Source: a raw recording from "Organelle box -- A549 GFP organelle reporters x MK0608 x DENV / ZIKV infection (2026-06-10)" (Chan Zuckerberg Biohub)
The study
Live A549 human lung adenocarcinoma cells carrying a GFP organelle marker and an mCherry virus reporter were imaged with or without dengue or Zika virus, and with the antiviral MK-0608 (an inhibitor of viral genome replication) or its solvent DMSO.

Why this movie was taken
It is one of 16 fields of the Zika virus plus DMSO condition (well C4); fields may overlap and are not independent replicates. Companion movies show uninfected cells and cells given 30 µM MK-0608. Top left: GFP-SEC61B, an endoplasmic reticulum marker. Top right: label-free phase, one plane. Bottom left: mCherry pAL17, a ZIKV translocation sensor; from general knowledge, not the record, such sensors are anchored in the endoplasmic reticulum and move into the nucleus once cut by the viral protease. Bottom right: merge, GFP green, mCherry magenta. There are only 4 frames, at 0, 6, 12 and 18 h after the first; filming began a few hours after virus was added, exact delay and dose not given. Spinning-disk confocal, 0.352 µm per pixel. GFP is a maximum projection that may not span the whole cell depth. Display gamma is 0.7, bright parts can saturate, and bleaching, drift and focus are uncorrected. Cells can move, divide or detach unseen between frames.

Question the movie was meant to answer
Do the distributions of the endoplasmic reticulum marker and the Zika sensor, and the cells' appearance, change over 18 h in this virus-exposed, vehicle-treated well, and if so, how and in which cells?

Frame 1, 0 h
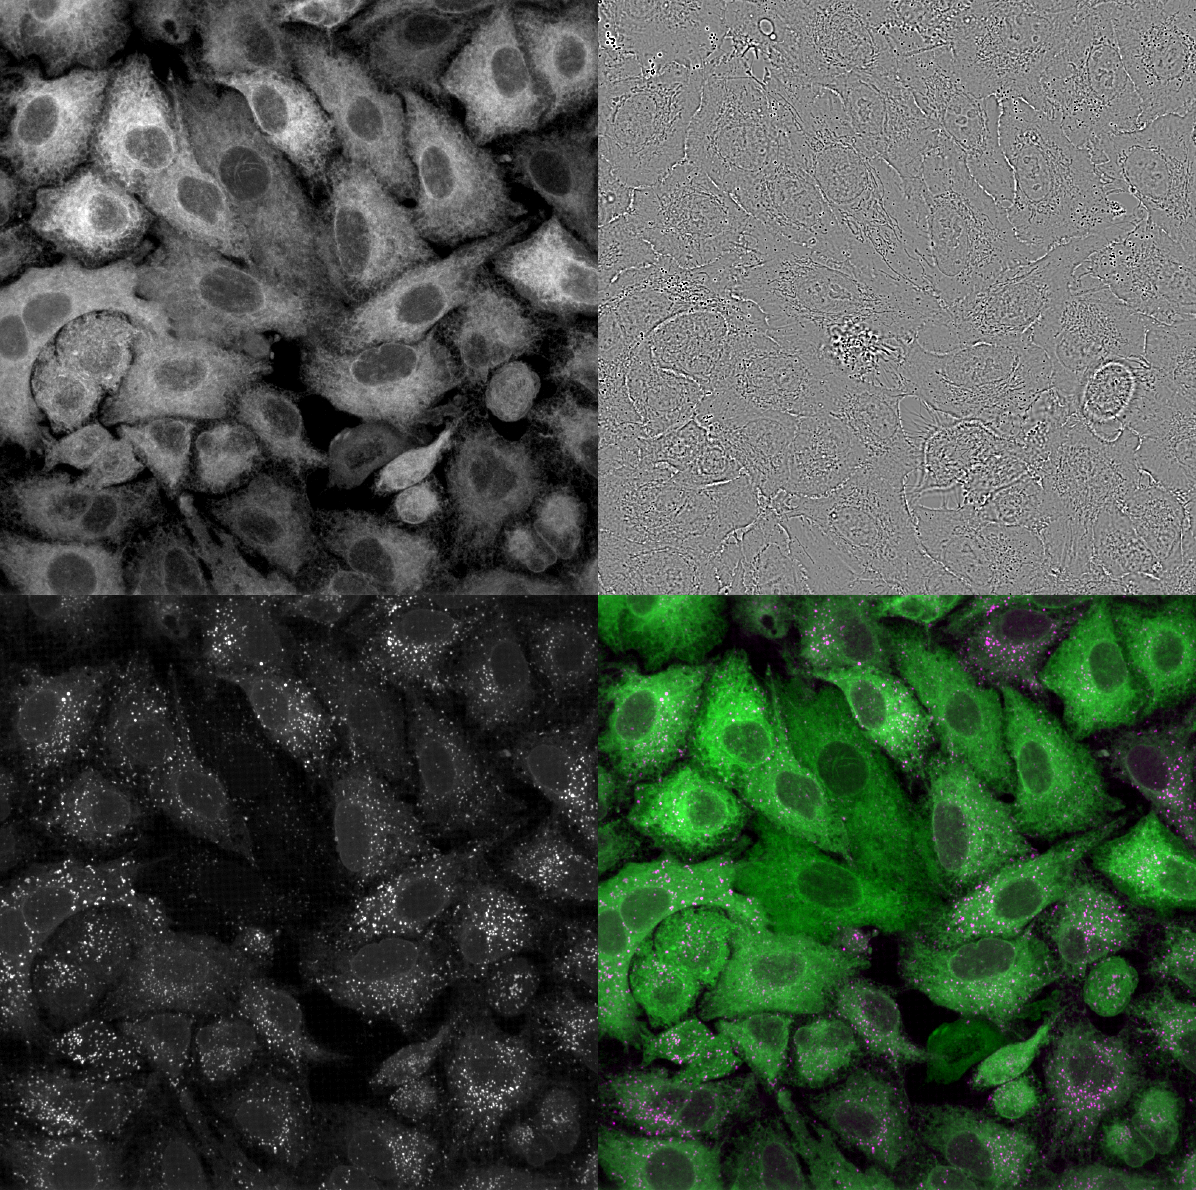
These A549 lung cells provide the membrane on which Zika virus builds its factory. SEC61B, part of the channel that passes new proteins into the endoplasmic reticulum (ER), marks a network continuous with the nuclear envelope. From other work, Zika RNA is translated at the ER, the viral NS2B-NS3 protease cuts the polyprotein there, and replication proceeds in pockets of remodelled ER, often gathered beside the nucleus (PMC10754076). The same protease should free the sensor from the ER to enter the nucleus, so nuclear mCherry would report viral protein activity, while ER reshaping would report factory building.

At this point, a few hours after virus was added, most cells still look spread and intact. Their ER extends as a fine mesh to the cell edge, rims the nucleus and leaves its interior dark. One cell has denser ER beside its nucleus, which could be early remodelling or simply thicker cytoplasm. The sensor sits mostly in cytoplasmic puncta, perhaps lysosomes or aggregates, over a weak diffuse signal; uninfected cells carry similar puncta. Some nuclei already carry faint mCherry, but none stands out clearly above its cytoplasm, so that is the baseline. Two large central cells have SEC61B but very little sensor, so a protease signal there would be dim. A few rounded cells and a granular clump, probably debris, show that some cells are already unhealthy or detaching, from any cause.

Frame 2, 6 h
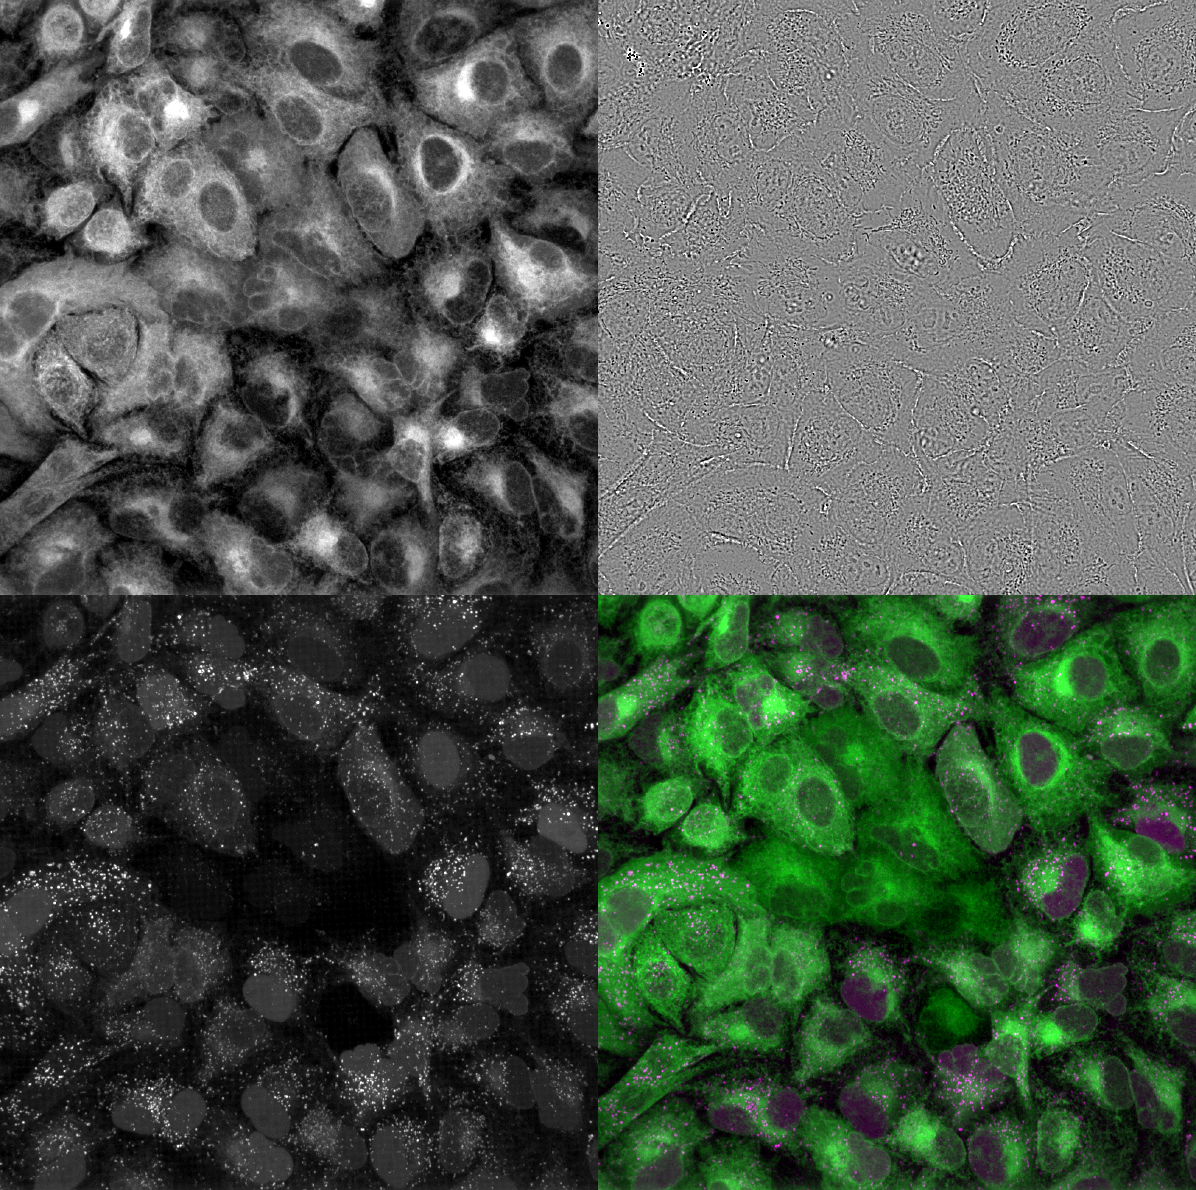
Zika infection now appears to be active in many of these cells, and the ER shows it before the sensor does. SEC61B has shifted from an even mesh to a dense patch or collar beside the nucleus, leaving thinner ER at the periphery, as when Zika gathers ER clusters into a perinuclear replication compartment (PMC10754076). Many nuclei are indented, kidney-shaped or lobed, often facing the patch. In other work, microtubule and vimentin cages form around Zika factories (PMC11891074), which could bend the nucleus, though abnormal division could also leave lobed nuclei.

Viral protease has probably begun to release the sensor, but only in some cells: mCherry fills about a quarter of the nuclei sampled at more than 1.5 times the surrounding cytoplasm, which no nucleus reached at 0 h. Most other nuclei are still near their cytoplasm, including several beside dense ER, and puncta remain outside, so that pool is probably not released. Other cells keep meshed ER and no nuclear enrichment, suggesting unequal timing or infection.

The sensor-poor central region, which held two large nuclei, now holds at least four nuclear areas, some lobed or fragmented, so these cells probably divided unseen, perhaps abnormally. Their ER patches suggest infection, while their faint nuclear sensor is not yet clearly enriched. Most cells remain attached, so remodelling precedes any widespread death.

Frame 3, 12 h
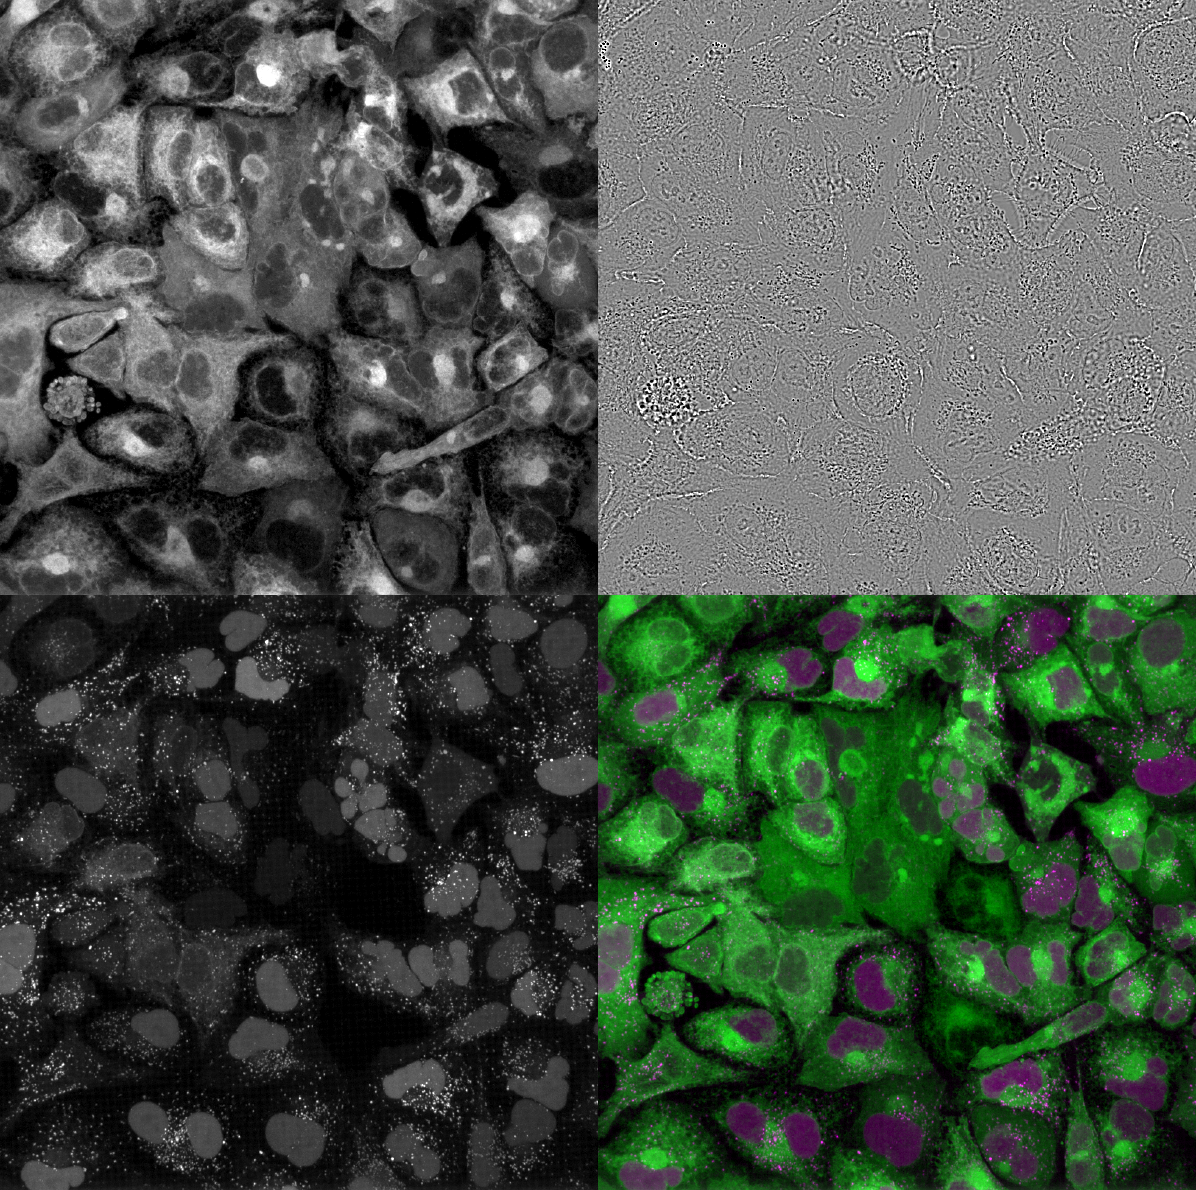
Viral protease activity now becomes visible across most of the population, making this the interval in which the sensor changes most. Nuclear sensor stands out in most sensor-expressing cells: sampled nuclei are typically about five times brighter than their cytoplasm, up from near equality, consistent with cut sensor accumulating and more cells crossing the detection threshold. Even the sensor-poor central nuclei, though dim, now exceed their own cytoplasm two- to fivefold, so they too probably contain active protease. A few neighbours still keep meshed ER and little nuclear enrichment, so the cells remain out of step.

Zika-driven remodelling has also advanced: the ER patches have condensed into compact, often rounded SEC61B bodies set into the hollow of a kidney-shaped or lobed nucleus. Probably, replication membranes keep gathering beside the nucleus and dent it, although SEC61B cannot show viral RNA or replication itself.

The central sheet holds several lobed nuclei with no clear borders between them, plus SEC61B globules and a ring. Overlapping cells or failed division could explain this; one fully fused cell is unlikely, because its nuclei differ about twofold in sensor and a shared cytoplasm should even them out. One cell, its sensor spread throughout and its ER surrounding an irregular dark area, may be in mitosis, although it has retracted rather than rounded. Another has rounded into a cluster of blebs, suggesting apoptosis, and gaps have opened around it, but most cells remain attached.

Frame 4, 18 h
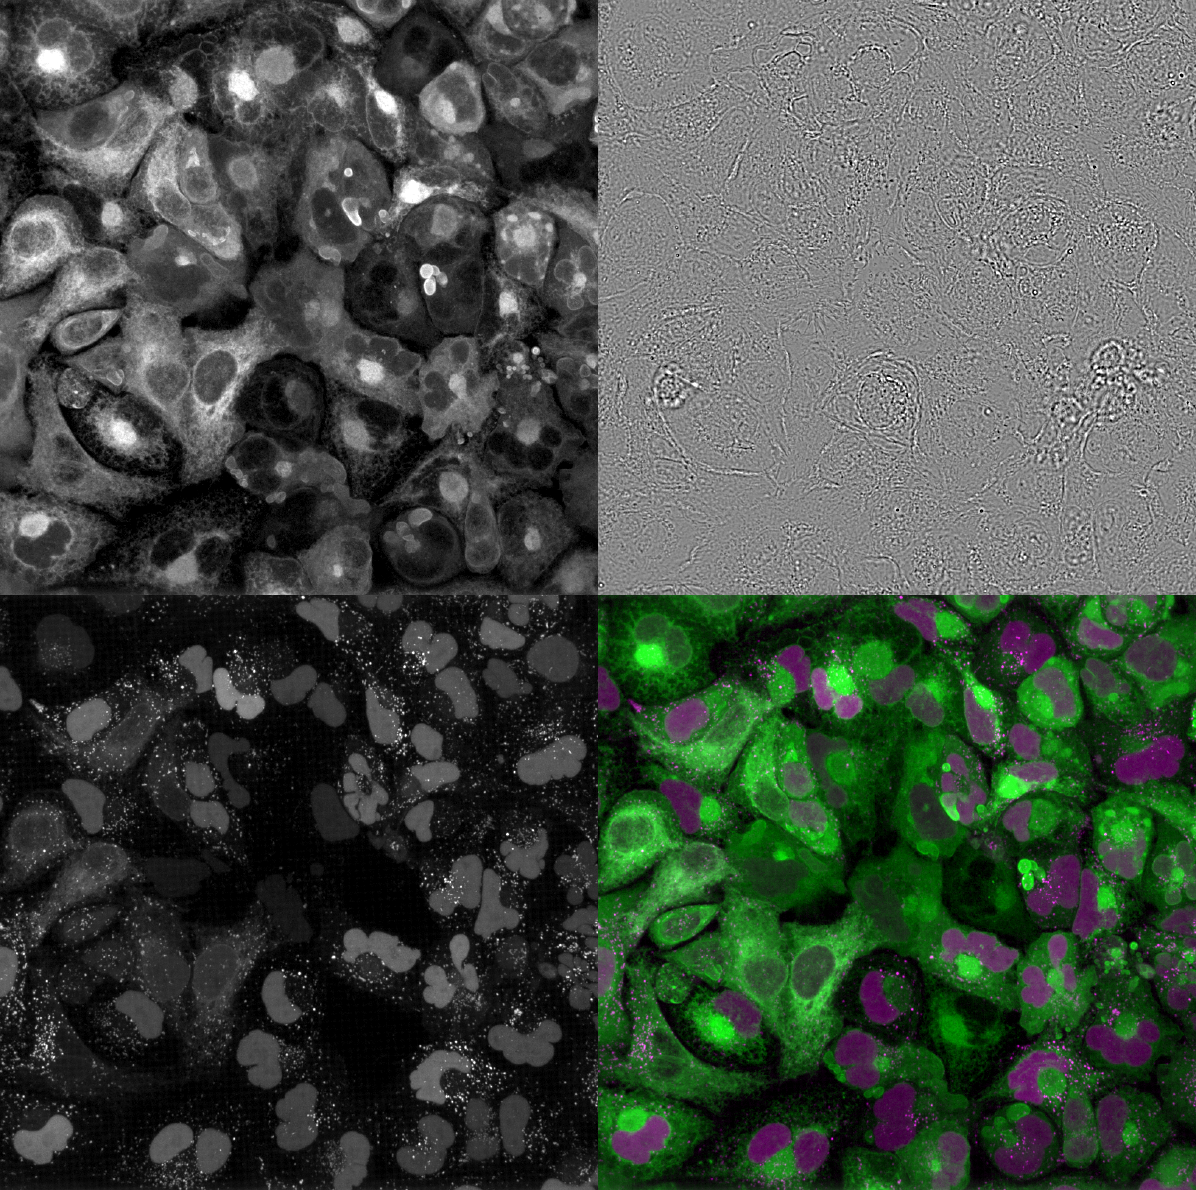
Infection now mainly deepens in cells already remodelled. Sensor-filled nuclei were already common at 12 h; the brightest have gained more sensor, and more are strongly deformed: below the central sheet, an oval nucleus has become a crescent around its SEC61B body, and a kidney-shaped one near the top is now split into lobes. Possibly the growing factory keeps pressing on the nucleus, although nothing here marks the cytoskeleton or measures force. Peripheral ER has thinned into coarse lace in several cells, total SEC61B signal has fallen about 15% since 12 h, and intensely bright globules and rings suggest collapsed or swollen ER.

On the left, a group of cells keeps meshed ER, smooth nuclei and nuclear sensor near the level of the cytoplasm, so they may be uninfected, late or resistant. The central sheet now shows separate territories, each with its own nucleus and still unequal nuclear sensor. Fresh bleb-like fragments on the right suggest another death, yet most cells remain attached.

Uninfected cells filmed for the same 18 h show neither progressive compact ER bodies nor strong nuclear sensor, so infection is the likely cause. A Zika field given MK-0608 shows both changes later and more weakly, as expected if they depend largely on viral genome replication.

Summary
Zika virus makes and processes its proteins at the ER of these A549 lung cells, so ER shape and a protease-released sensor give two views of infection. At 0 h, SEC61B marked an even ER mesh around mostly smooth nuclei, and the sensor lay mainly in cytoplasmic puncta. By 6 h, many cells had dense ER beside the nucleus, but the sensor clearly filled only about a quarter of the nuclei sampled. By 12 h, ER patches had condensed into compact bodies set in nuclear hollows, and nuclear sensor was widespread, probably because viral protease had cut it. By 18 h, nuclei were more lobed or crescent-shaped, peripheral ER had thinned to coarse lace in several cells, and bright globules and rings were prominent. These changes fit a growing replication factory that gathers ER beside the nucleus (PMC10754076) and may bend it. A few cells blebbed, but most stayed attached, so remodelling came well before widespread death.

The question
Yes: all three changed. ER went from mesh to juxtanuclear patches (6 h), compact bodies (12 h), then lace and globules in some cells (18 h). The sensor lagged: nuclear enrichment was limited at 6 h, rose most by 12 h (typically about five times the cytoplasm) and persisted at 18 h, while some puncta remained. Nuclei became lobed, and scattered cells blebbed (12 and 18 h). A left-hand group kept meshed ER and little nuclear enrichment; the central sensor-poor cells showed ER patches at 6 h and dim but distinct nuclear sensor from 12 h. Six-hour gaps prevent reliable tracking of most cells. Three uninfected fields, with or without MK-0608, lacked progressive compact ER bodies and widespread strong nuclear sensor, and a second Zika plus DMSO field repeated both, so infection is the likely cause. One Zika field given MK-0608 showed both later and more weakly, so the drug delayed rather than abolished them there. Few wells were compared, and the cause of nuclear lobing is less certain, because some uninfected cells also have lobed nuclei.

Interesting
1. Strongly lobed nuclei still hold the sensor inside sharp borders at 18 h, and one cell at 12 h has a cluster of small sensor-filled bodies. The nuclear envelope may bend without losing its barrier, although tight binding inside the nucleus would look similar, and failed mitosis could also make lobes. Other work finds microtubule and vimentin cages around Zika factories (PMC11891074), yet factory movement independent of microtubules and actin (PMC10754076). I am confident of the shapes, not the cause. Minute-scale imaging with DNA and lamin markers, with and without microtubule disruption, would test this.

2. The cells that keep meshed ER at 18 h lie next to one another. They could share interferon protection, a clonal resistance or simply late infection; confidence is moderate to low. Staining for viral RNA and an interferon-induced protein, then blocking JAK signalling, would separate these.

3. On the left, granular cells seem enclosed by a large cell at 0 and 6 h, and a blebbed body lies there at 12 h. This may be cell-in-cell engulfment followed by death; confidence is low because overlap looks similar. Z-stacks with a membrane dye, in uninfected cells too, would test it.

